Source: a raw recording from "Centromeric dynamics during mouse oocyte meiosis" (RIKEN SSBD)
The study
Confocal time-lapses of mouse oocytes in meiosis, concerning SUMO, PIAS ligases (SUMO E3 enzymes), Sgo2 and PP2A at centromeres, and centromeric cohesion.

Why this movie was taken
It is one of several recordings of Sgo2-/- oocytes expressing mNeonGreen-PIAS1-CENP-C, in which CENP-C targets PIAS1 to kinetochores. The collection also has Sgo2+/+ oocytes expressing mNeonGreen-CENP-C without PIAS1; that these are the controls for this oocyte is an inference. Left panel: fluorescence, a maximum projection of 21 planes 1.2 µm apart; green is the fusion, magenta is not named for this set but is probably H2B-mCherry (chromosomes). Right panel: transmitted light, middle plane only. Field about 30 µm, 398 frames about 1.81 min apart, 0 to 717.2 min. The meiotic stage at the first frame is not recorded, and no treatment is stated. Depth is lost in the projection, and chromosomes can leave the field. Whole-field jumps are probably microscope re-centring. Contrast is fixed per channel, images are smoothed, bleaching is uncorrected, and 6 frames are black because they are missing.

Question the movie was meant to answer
In an oocyte lacking Sgo2 with PIAS1 targeted to kinetochores, how do the chromosomes and the green signals on them behave over about 12 h? (Inferred; the record states no question.)

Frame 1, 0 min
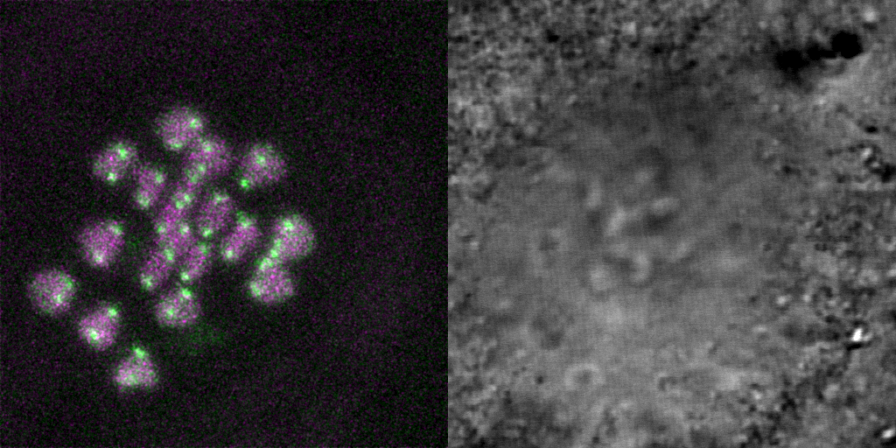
This is a mouse oocyte in the first meiotic division. Its 20 chromosome pairs are normally held as bivalents by crossovers and by cohesin along the arms. A microtubule spindle pulls the kinetochores of the two homologs toward opposite poles. At anaphase I, separase cleaves arm cohesin, and other work shows that Sgo2 brings PP2A to centromeres, where it shields the cohesin containing Rec8 so sister chromatids stay paired until meiosis II. This oocyte lacks Sgo2, while CENP-C holds the SUMO ligase PIAS1 at kinetochores. The movie can therefore show how chromosomes align, separate and keep or lose sister pairing under that combination.

The oocyte appears to be in prometaphase I. The nuclear envelope has probably already broken down, since the condensed chromosomes lie in a granule-poor region with no nuclear border visible. Roughly 18 to 20 compact bodies can be distinguished, and many carry mNeonGreen-PIAS1-CENP-C foci near two opposite ends, as expected for bivalents with each homolog's sister kinetochores close together. Arm cohesion therefore seems intact, as it should before separase acts. Several central bivalents are elongated with similarly tilted axes, perhaps already under spindle tension, while rounder ones are scattered around them. No single metaphase plate has formed, although the projection hides depth.

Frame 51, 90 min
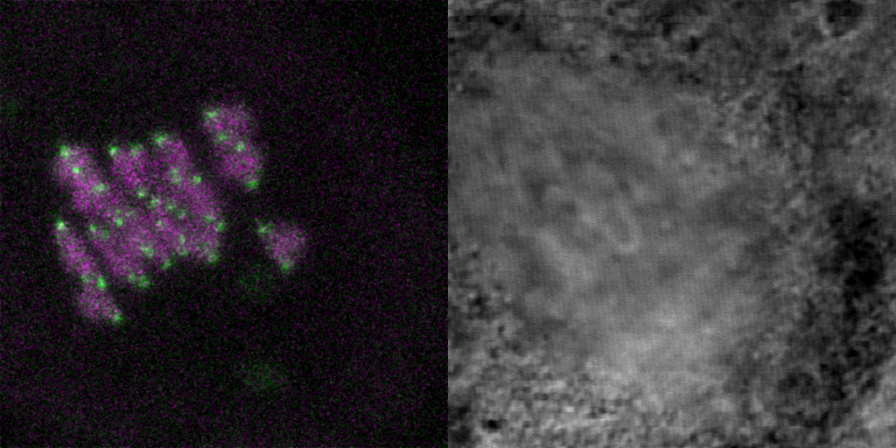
The bivalents are becoming bioriented as a bipolar spindle takes hold, carrying the oocyte from early prometaphase toward metaphase I. Until about 45 min they shuffled without a lasting common axis, so the shared tilt at 0 min was probably not sustained spindle tension. From about 60 min, bivalents lengthened and turned parallel, and by 90 min most lie side by side in a broad plate, with mNeonGreen-PIAS1-CENP-C foci at many opposite ends. Homologous kinetochores are probably now pulled toward opposite poles by microtubules, while crossovers and arm cohesin resist. Fine streaks along the same axis in the granule-poor zone probably reflect spindle fibres.

No bivalent has clearly come apart, so arm cohesion appears to hold under this load without Sgo2. One compact bivalent remains beside the main group and may not yet be fully bioriented. Spindle rotation could exaggerate the tightening in projection, but hardly explains the stretching of so many bivalents.

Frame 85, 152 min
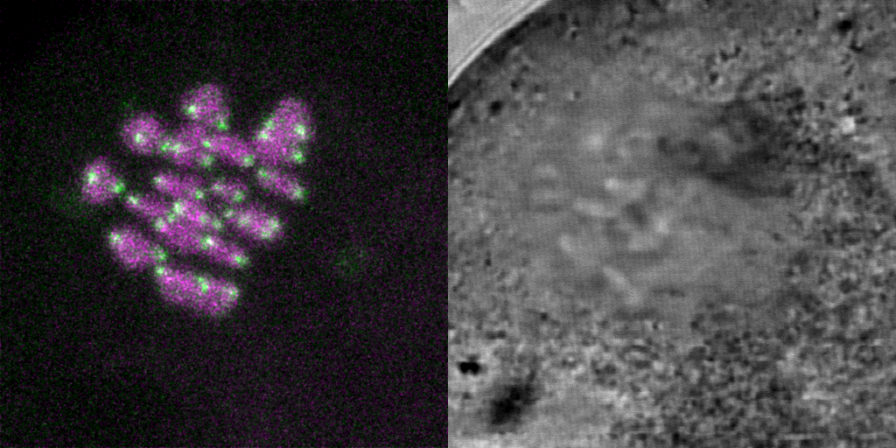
The oocyte completed most of its alignment into metaphase I, then its spindle probably tilted. By 121 min the bivalents had packed into a band about 8 µm thick, with mNeonGreen-PIAS1-CENP-C foci along both faces, as expected when homologous kinetochores are pulled toward opposite poles. The compact outlier, still apart at 110 min, was no longer separate, so it had probably joined the plate.

The narrow band was brief: the group was already broadening by 125 min and was about 14 µm thick by 136 min, and by 152 min individual bivalents stood apart, several rounded at the edge with a bright focus near their centre. This fits a plate seen obliquely, with some bivalents pointing partly along the viewing axis; spindle streaks also faded from the middle plane. Real loosening of the plate remains possible. No two chromosome sets have separated, so anaphase I has not begun.

The oocyte's edge now enters the field, perhaps because the spindle is migrating toward the cortex, although re-centring or a depth shift could also expose it.

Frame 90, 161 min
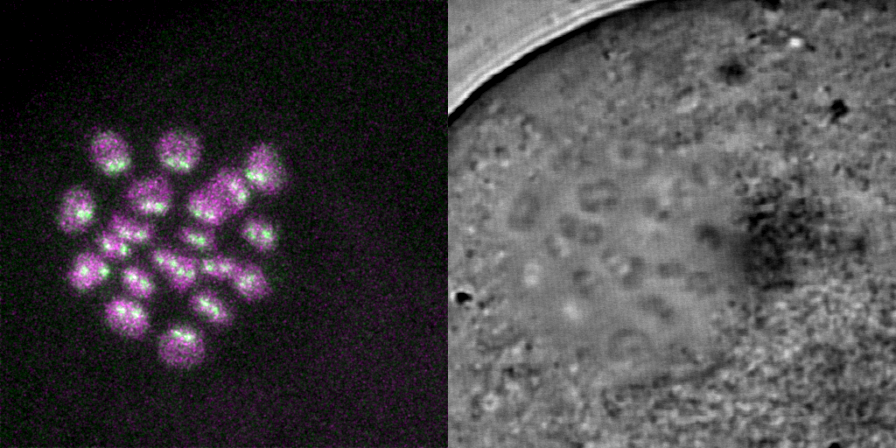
The metaphase I spindle has probably continued to tilt until it is viewed nearly end-on, which strengthens the earlier reading of an obliquely seen plate. Over 9 min the bivalents shortened together in projection and the mNeonGreen-PIAS1-CENP-C foci at their opposite ends drew close, while the bodies spread apart laterally. Faint, diffuse fusion signal beyond the plate, perhaps at a spindle pole, also moved toward the chromosomes, as foreshortening predicts. A loss of tension could bring homologous kinetochores together too, but would not readily explain this coordinated spreading.

The spindle's cross-section is now exposed: bivalents fill a roughly circular area, and the outer ones carry their foci on the inward side with chromatin outward. Kinetochores are probably held by spindle fibres while the arms are pushed outward. The close pairs are therefore probably overlapping homologous kinetochores, not split sisters. About 18 to 20 bodies remain distinguishable, with no sign of anaphase, so arm cohesion still appears intact.

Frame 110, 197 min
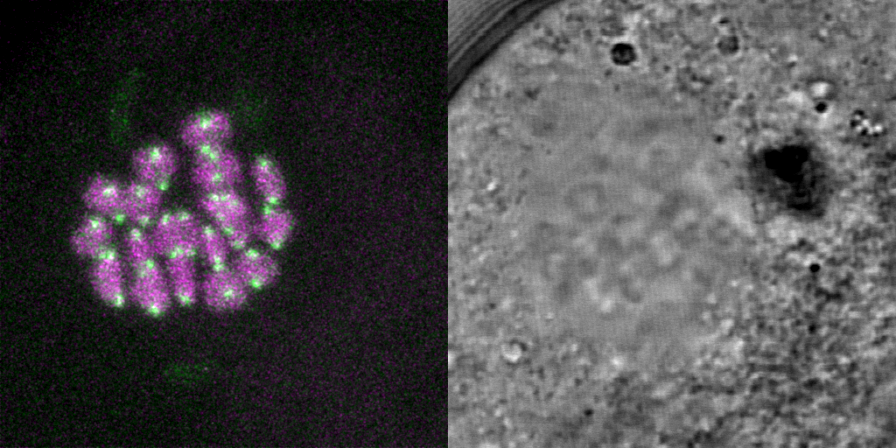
The metaphase I spindle has probably swung back from its near end-on orientation, while its bivalents stay intact and bioriented. Around 166 to 173 min the mNeonGreen-PIAS1-CENP-C foci of each bivalent still lay close together. From 179 min, and more clearly from 184 min, many bivalents lengthened along a shared axis, their foci moving to opposite ends. This axis differs from that at 161 min, so the spindle seems to have tilted out in a new direction. Renewed kinetochore tension could also separate the foci, but faint fusion signal appeared beyond both sides of the plate by 184 min and spread slightly outward, as expected if spindle poles were emerging from above and below the chromosomes. This supports the earlier tilt reading; why the fusion is at poles is unclear.

Homologous kinetochores remain joined by chromatin and no anaphase has begun, so arm cohesion still appears to resist spindle pulling without Sgo2. Sister centromere protection remains untested until separase acts.

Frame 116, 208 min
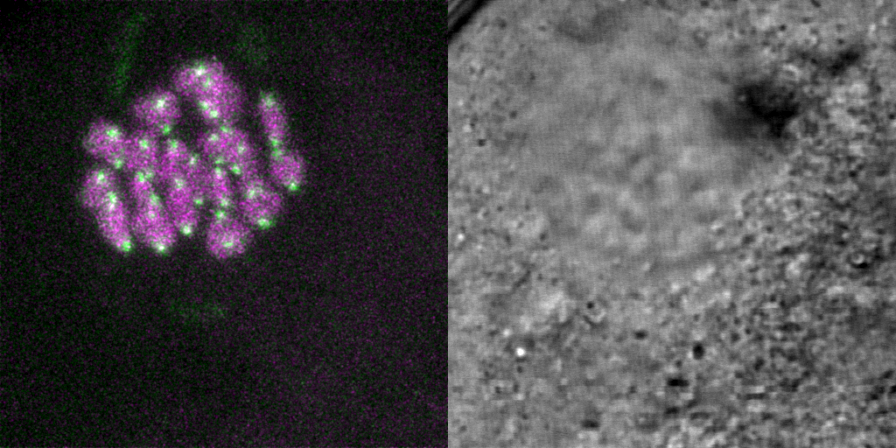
The oocyte remains in metaphase I, and its spindle probably rocks slightly without making progress toward anaphase. Around 201 to 202 min the bivalents crowded together and their shared axis leaned further over, but by 206 to 208 min they had spread apart again near their 197 min arrangement. Such a quick reversal fits rotation of the whole spindle better than real loosening and tightening of the plate.

Most bivalents still carry mNeonGreen-PIAS1-CENP-C foci at opposite ends with chromatin between them. Where foci of neighbours meet end to end, two bivalents probably overlap in this oblique view, so these are not separating homologs. The polar fusion signal stays at a similar distance on both sides, giving no sign of spindle elongation. On one side it forms two patches, perhaps a broad or split pole, as could occur when several microtubule-organizing centres build the pole without centrioles.

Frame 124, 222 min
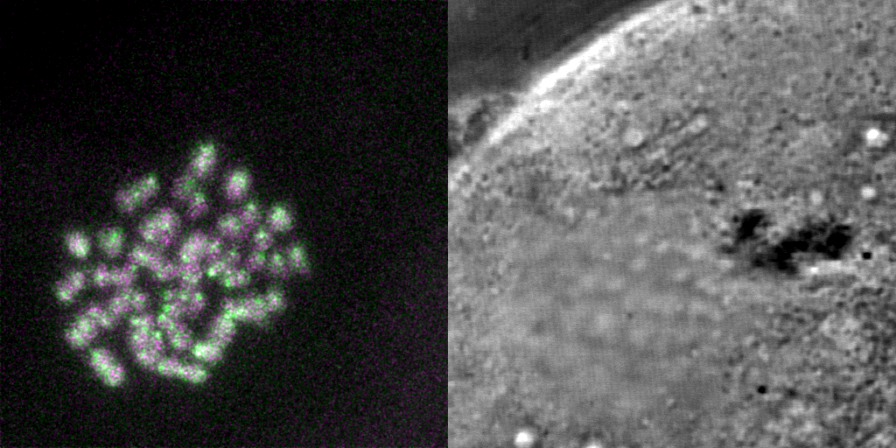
The oocyte has probably entered anaphase I: its bivalents come apart within a few minutes, as expected if separase has cleaved arm cohesin. Bivalents were still intact at 213 min. By 217 min many of their ends carried two or more mNeonGreen-PIAS1-CENP-C foci, perhaps because sister kinetochores were moving apart. By 220 min the thick bodies had broken into many smaller ones, roughly 35 to 40, which is closer to 40 separated homologs than 80 free chromatids. Overlap makes that count uncertain, so loss of sister pairing without Sgo2 is possible but not established.

Two chromosome sets are not resolved. The spindle may be separating them along the viewing axis, hidden by projection, or cohesion may be failing without orderly segregation.

The fusion also spreads from discrete foci over much of the chromatin by 222 min, while its polar signal fades after 213 min. Falling Cdk1 activity might alter its binding at anaphase, but this is a guess.

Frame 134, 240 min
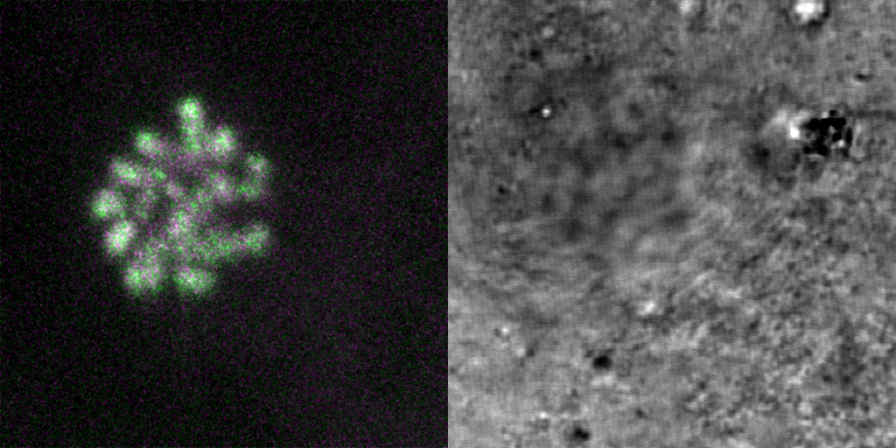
The oocyte is probably in anaphase I with its homologs parting in an orderly way, mostly along the viewing axis, so the 222 min alternative of cohesion failing without segregation now looks less likely. Between 222 and 228 min the chromosomes spread sideways, as if two overlapping sets were sliding past each other. Between 228 and 229 min those on one flank disappeared at once while the others kept their arrangement, leaving roughly 18 to 20 bodies. That fits one homolog set falling outside the imaged depth; the abruptness and a simultaneous change in the transmitted-light view point to refocusing rather than to a sudden movement of the chromosomes. The halving strengthens the count of about 40 homologs. Several of the remaining bodies look two-lobed, but sister pairing remains unproven, since released chromatids could travel side by side.

From 231 to 240 min the remaining set rearranged into a rosette while keeping its width of about 13 µm, probably with spindle fibres holding kinetochores toward a pole and arms pointing outward. mNeonGreen-PIAS1-CENP-C now covers the chromatin diffusely, although blur may hide kinetochore foci. Polar body formation is not visible.

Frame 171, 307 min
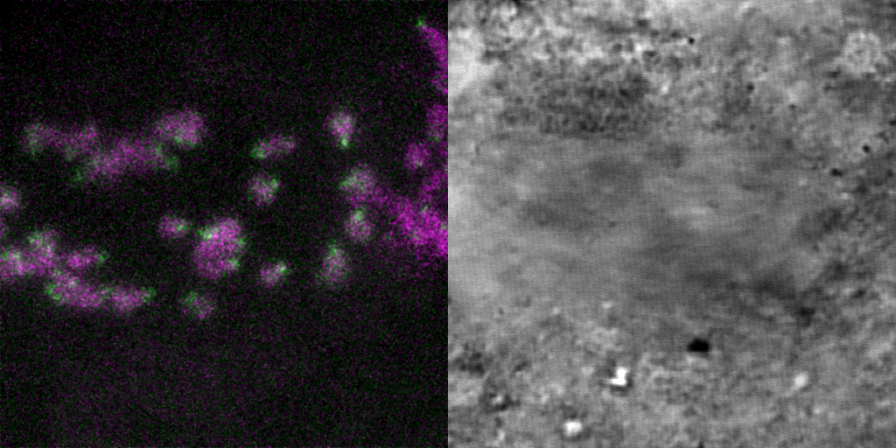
The oocyte has probably passed from telophase I into early meiosis II, where its chromosomes disperse instead of re-forming a plate. The rosette packed into an increasingly uneven clump until about 275 min, then loosened by 285 min as a few bodies broke away. By 307 min small bodies and clusters lie scattered through a long, granule-poor zone that probably contains the new spindle.

Several of these bodies are small, with mNeonGreen-PIAS1-CENP-C mainly at one side or end, as expected of single chromatids. Without a sister, a chromatid cannot biorient stably and drifts along the spindle. Other work finds such premature separation in oocytes lacking Sgo2, so PIAS1 targeting probably has not restored protection here. Dyads still congressing remain possible, since clustering prevents a count.

The fusion has largely left the chromatin for edge foci, perhaps as Cdk1 activity rises again. A chromatin mass with little fusion at the field's edge may be the departed homolog set, possibly in a polar body.

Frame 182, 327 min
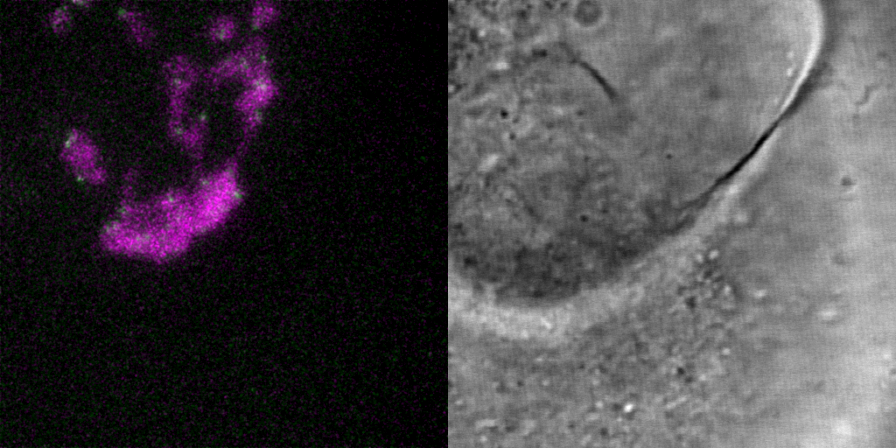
The movie now follows a second chromatin mass, probably the homolog set that left in anaphase I and now in the first polar body, as suggested at 307 min. As the microscope re-centres, a thick chromatin crescent appears, lying along a sharply curved cell edge by 318 to 320 min. A line inside that edge may mark where polar body and oocyte overlap, or a remnant of the central spindle, but no complete boundary is visible, so chromatin against the oocyte cortex remains possible.

The crescent carries few mNeonGreen-PIAS1-CENP-C foci, while strands and loops extend from it and become fewer beside it by 323 min. The polar body probably keeps its chromosomes clumped, with little fusion supply or kinetochore binding. At 318 min, in the same frame, the scattered bodies carry roughly twice as much fusion signal over their chromatin, so bleaching alone does not explain the difference. Compaction is not certain, since the view and depth also changed.

The scattered small bodies, many with foci at one end until 318 min, still resemble single chromatids. Most leave the field or focal range by 323 min, so their segregation cannot be followed in this interval.

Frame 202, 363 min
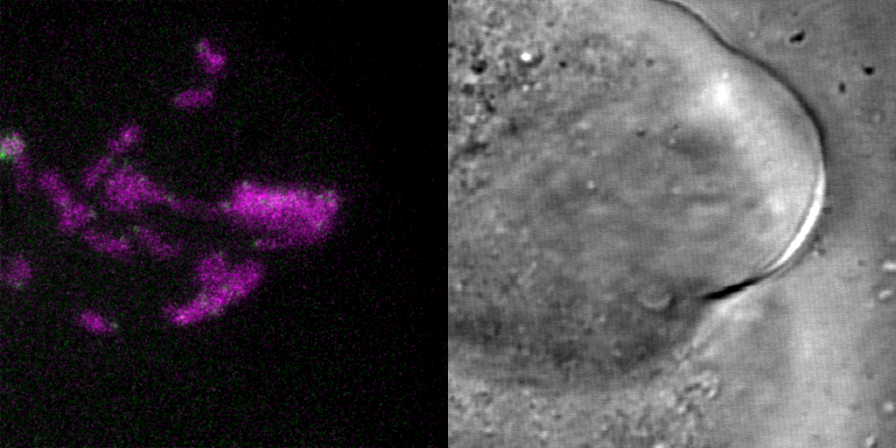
The chromosomes near the curved cell edge are probably being pulled or carried apart as that part of the cell bulges. The chromatin crescent folds into a V by 340 min, its arms are nearly separate by 350 min, and two masses lie apart by 358 to 363 min. One mass stays close to the bulge's apex, trailing a thin chromatin thread toward an inner cluster. The thread suggests tangled or stretched chromatin. No ordered pair of sets appears, so this is probably not an anaphase, though turning of a folded mass could exaggerate the split.

A cleft deepens at one side of the bulge, but no boundary divides it from the granular cytoplasm. The polar-body reading is therefore less secure: chromatin under the oocyte cortex, which in other mouse oocytes can make the cortex protrude, remains plausible. In favour of two compartments, bodies with brighter mNeonGreen-PIAS1-CENP-C reappear from 340 min on the granular side, while chromatin in the bulge carries little fusion.

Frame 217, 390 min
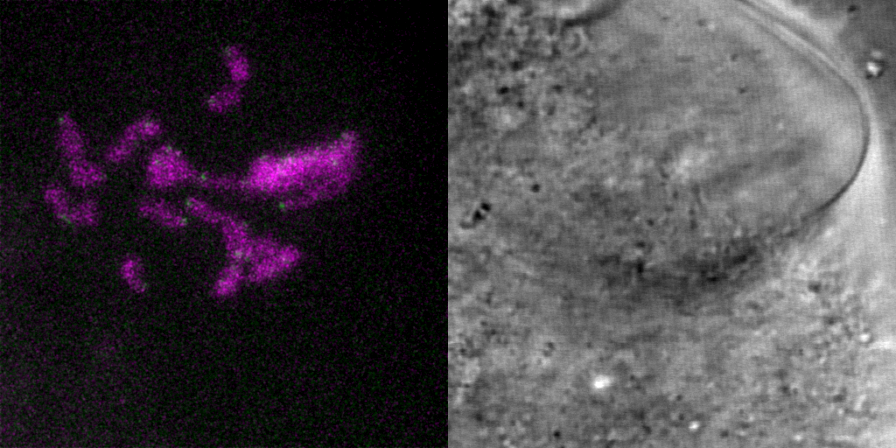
The chromosomes have largely stopped moving apart and hold an irregular arrangement, so the split seen up to 363 min has not developed into ordered segregation. The compact mass near the bulge's apex and the inner cluster stay joined by the chromatin thread, and if anything come slightly closer, perhaps through tilt. The smaller bodies keep their places relative to one another, while the lower mass opens into a branched cluster. Spindle fibres or chromatin entanglement probably hold them; faint streaks run roughly along the thread, but a working bipolar spindle is not evident.

The cleft noted at 363 min flattens by about 372 min and the bulge becomes more pointed, so it was not a committed cleavage furrow. No border to the granular cytoplasm is resolved, so a cortical protrusion remains possible. A polar body is still the better fit, because this is the set that parted from the oocyte's own chromosomes and its fusion signal keeps declining, although focus changes by 387 to 390 min.

The bright mNeonGreen-PIAS1-CENP-C body leaves view by 369 min; the remaining chromatin shows only sparse, weak foci, too few to establish sister pairing.

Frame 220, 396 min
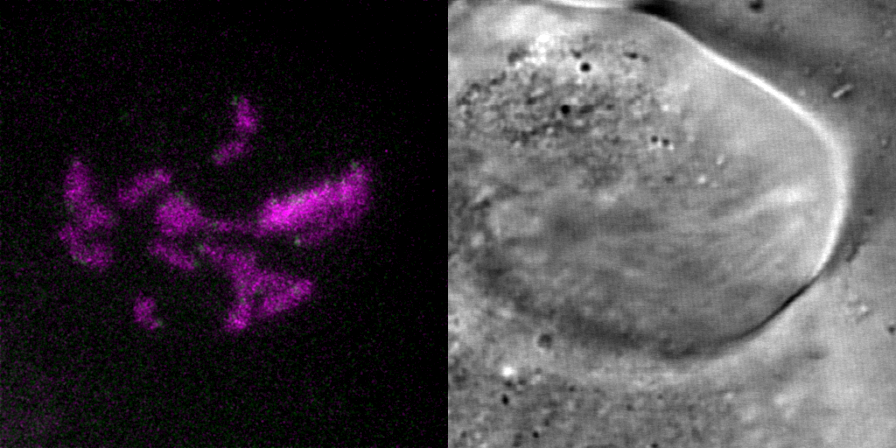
The chromosomes barely moved relative to one another in these 6 min. The compact mass near the apex is still joined to the inner cluster by the chromatin thread, and the branched cluster and smaller bodies keep their spacing, so they are probably still held by fibres or entanglement rather than segregating. mNeonGreen-PIAS1-CENP-C foci stay sparse and weak.

What changes is mainly the view of the cell around them, probably through a shift in focal depth. The bulge's edge can now be followed around its underside, setting its chromosome-containing interior apart from the granular material beyond. This makes a large first polar body beside the oocyte more likely, although the far side lies outside the field and a connection could remain there.

By 396 min, streaks fan inward from near the apex. The brightest overlies the compact mass and may be chromatin itself; the finer ones beside it could be microtubule bundles, but no two-poled spindle is resolved.

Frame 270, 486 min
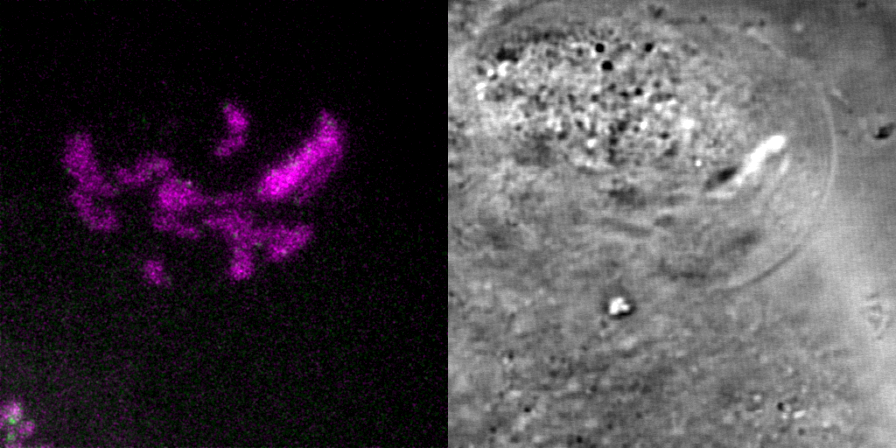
The chromosomes in the bulge are essentially arrested relative to one another: over 90 min the compact mass, its chromatin thread, the branched cluster and the outlying bodies keep the same arrangement. One abrupt event interrupts this. Between about 461 and 466 min the mass turns by 25 to 30°, the whole group becomes narrower in projection, and the compartment's outline in transmitted light becomes almost circular and over 20 µm across. The compartment has probably rolled or rounded up, with a focus shift at the same time. Entanglement or a passive, gel-like cytoplasm could hold the chromosomes as well as fibres could; nothing indicates active segregation.

A first polar body now looks the likeliest home for these chromosomes. From 410 to 455 min a smooth border follows the compartment's underside, and by 441 min, then again at 486 min, a separate chromatin group appears beyond it, in the granular cytoplasm. That group, probably the oocyte's own, carries bright mNeonGreen-PIAS1-CENP-C foci, whereas the fusion on the bulge's chromatin has dimmed further since 396 min. Bleaching alone cannot explain that. A hidden connection remains possible.

The bright rod in transmitted light coincides with the compact mass, so the strongest streak at 396 min was probably dense chromatin, exposed by the focus shift.

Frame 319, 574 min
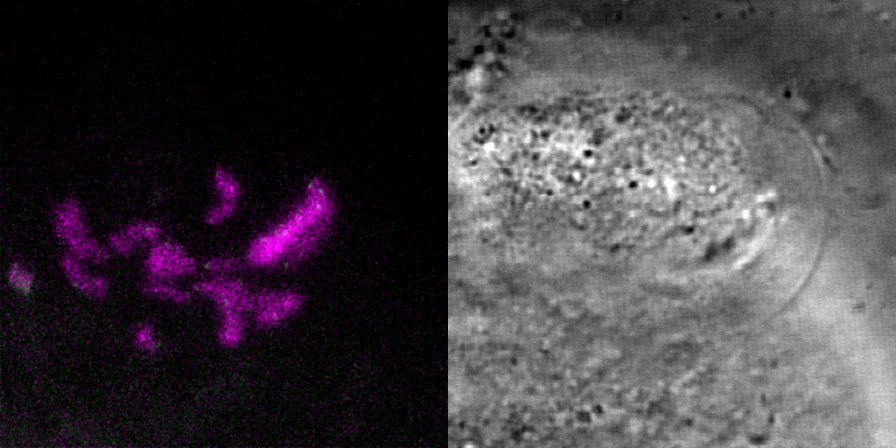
The chromosomes in the probable polar body remain arrested: the compact mass, its chromatin thread, the branched cluster and the outlying bodies keep their arrangement for another 88 min. Moving together as the field shifts, they show no sign of segregation, and their mNeonGreen-PIAS1-CENP-C signal is now almost gone.

Chromatin with stronger fusion, probably the oocyte's own, behaves differently. Part of the group seen at 486 min is still in view at 500 min and nothing is visible at 515 min. From 524 min one small rod with a bright focus at one end can be followed in nearly every frame. Measured against the polar-body set, it advances about 15 µm by 560 min, roughly 0.4 µm per minute, passing beside or over the outlying chromatin, and then drifts only about 2 µm outward by 574 min. It is probably an unpaired chromatid carried by microtubules or cytoplasmic flow, though oocyte rotation could also move it. The overlap in projection does not show that it entered the polar body. At 573 min several more fusion-bright bodies touch the field's edge, so the oocyte's chromosomes are still close by.

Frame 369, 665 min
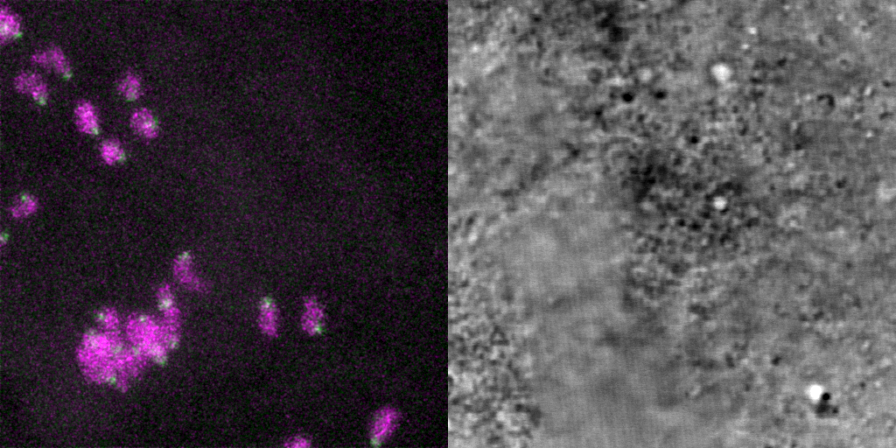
The oocyte's own chromosomes come back into view from about 582 min. They probably remain in an arrested meiosis II-like state, with many sisters already apart. For a few minutes, until 585 min, they share the field with the probable polar-body set: the oocyte's rods carry bright mNeonGreen-PIAS1-CENP-C, the polar-body chromatin almost none, so the two sets have clearly diverged in kinetochore binding or fusion supply.

By 587 min about ten small rods lie outside the central cluster, most with one focus at one end, as expected of single mouse chromatids, whose centromeres are near-terminal. This strengthens the 307 min reading that sister protection was lost, as in other oocytes without Sgo2, which enter meiosis II with their sister chromatids already separated (PMC5612927). A few adjoining rods, such as a V-shaped pair at 589 min, could still be joined dyads or may only overlap.

The granule-poor, faintly streaked zone around them is probably a spindle. Within it, clumps separate at 605 min lie together by 634 min and look more compact by 665 min, although rotation could contribute. Other rods lie on both sides of the cluster, their foci pointing in varied directions, probably because unpaired chromatids cannot biorient stably. No two sets separate, so there is no sign of anaphase II.

